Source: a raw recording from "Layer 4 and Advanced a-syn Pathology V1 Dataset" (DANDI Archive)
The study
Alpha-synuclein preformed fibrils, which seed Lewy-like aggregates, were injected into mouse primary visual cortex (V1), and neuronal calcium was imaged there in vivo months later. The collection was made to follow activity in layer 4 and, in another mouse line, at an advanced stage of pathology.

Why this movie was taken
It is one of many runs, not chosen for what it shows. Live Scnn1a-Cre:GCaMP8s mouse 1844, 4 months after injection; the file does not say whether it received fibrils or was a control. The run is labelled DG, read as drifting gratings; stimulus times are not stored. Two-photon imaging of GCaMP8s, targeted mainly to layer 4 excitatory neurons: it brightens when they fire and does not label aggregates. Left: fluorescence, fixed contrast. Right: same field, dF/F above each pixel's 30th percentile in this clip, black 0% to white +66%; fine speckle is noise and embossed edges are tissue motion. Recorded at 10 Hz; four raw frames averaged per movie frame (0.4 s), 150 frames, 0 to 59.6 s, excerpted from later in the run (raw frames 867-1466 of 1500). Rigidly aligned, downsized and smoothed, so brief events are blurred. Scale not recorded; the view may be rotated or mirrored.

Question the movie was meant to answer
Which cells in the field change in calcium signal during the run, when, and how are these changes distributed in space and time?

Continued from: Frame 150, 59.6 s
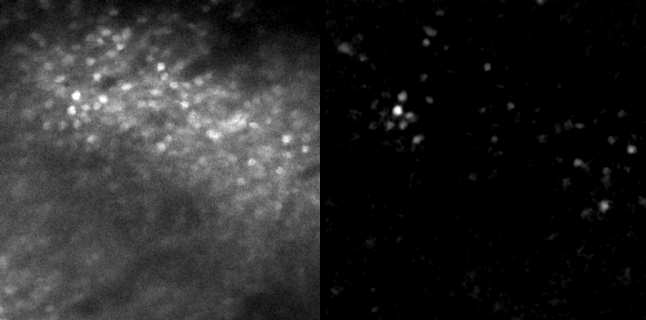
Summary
Layer 4 excitatory neurons of V1 receive thalamic visual input and relay it mainly to layer 2/3. Spiking admits calcium, which GCaMP8s reports; the signal falls when firing stops. Throughout the minute, these neurons fired in sparse bouts of changing membership. Judged against their surroundings, between 3 and 28 of about 280 candidate somata were active at once. Lulls came near 7, 13.6 to 14.0, 26.4 to 27.6, 35.2, 38.4 and 44.8 to 46.8 s, and the busiest stretches at 17 to 19 and 53 to 54.5 s. Separated cells often joined within a second (38.4 to 38.8 s), then handed over to others, as between 16.4 and 17.2 s.

Some cells outlasted their neighbours: one below the vessel gap from 7.6 to about 14 s, and upper-edge somata from 16 to 24, 30 to 36.4 and 38.4 to 42.8 s, probably through repeated spiking. Others formed compact groups: a trio at 51.6 to 52.0 s and an outer-end cluster building from 53.2 s to the end. The whole field, cell-poor tissue included, also brightened and dimmed by more than a tenth, often within 0.4 s. In-plane movement tracked this poorly. Dark frames such as 18.4, 34.0, 34.8 and 51.2 s therefore look more silent than the somata were.

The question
The movie answers this largely. Strong, discrete somata across the band and corner group change, staggered and interspersed with quiet neighbours; about 115 rose at least 25% above their surroundings for two or more frames, typically for 2 to 6 s in all. The best evidence is at 0.0, 17.2, 37.6, 44.4, 51.6 to 54.4 and 59.6 s, where discrete signals stand out from the background and several brighten in raw fluorescence too. Saturation, 0.4 s averaging, field-wide swings and tissue shifts of up to about 0.8 pixel limit exact onsets and cell counts. Without stimulus times or treatment, the movie cannot show whether gratings drive these changes or whether pathology alters them.

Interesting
1. Neighbouring somata sometimes fire as compact groups (51.6 to 52.0 s; 56.8 to 59.6 s), although touching cells can also peak at different times (16.4 to 17.2 s). Over the clip such groups are exceptions: activity correlations are very low, about 0.07 for adjacent somata and 0.02 or less farther apart, and light spilling between adjacent cells could inflate the former. In other work tuning in mouse V1 clusters only weakly, with a length constant near 40 µm (PMC4974656). Recording the same cells across repeated gratings and grey screen would test shared input; holographic stimulation could probe recurrent coupling.

2. A few cells stay active through lulls (7.6 to 14 s; 30 to 36.4 s; 38.4 to 42.8 s). They may be more excitable, receive sustained input or clear calcium slowly. Persistence is likely, its mechanism a guess. In another fibril model, seeded in striatum and imaged in somatosensory cortex, neurons were hyperactive (PMC8643497), but nothing here shows that these cells are. Targeted electrophysiology would separate spiking from slow clearance; comparing fibril and control mice, with aggregate staining afterwards, would test a pathology link.

3. The field-wide swings may carry biology. New somatic onsets coincide with them more than chance (correlation 0.45), resting somata brighten less than half as much as the field, and local glow follows local somatic activity. Neuropil in layer 2/3 of V1 fluctuates coherently over at least 200 µm (PMC5519560), so shared synaptic input is a candidate. Yet drops of about a sixth in 0.4 s are fast for calcium clearance, and similar swings occur in three other recordings checked, including a spontaneous run, so focus or brightness changes are not excluded. A calcium-insensitive reference fluorophore, with running and pupil records, would test this.

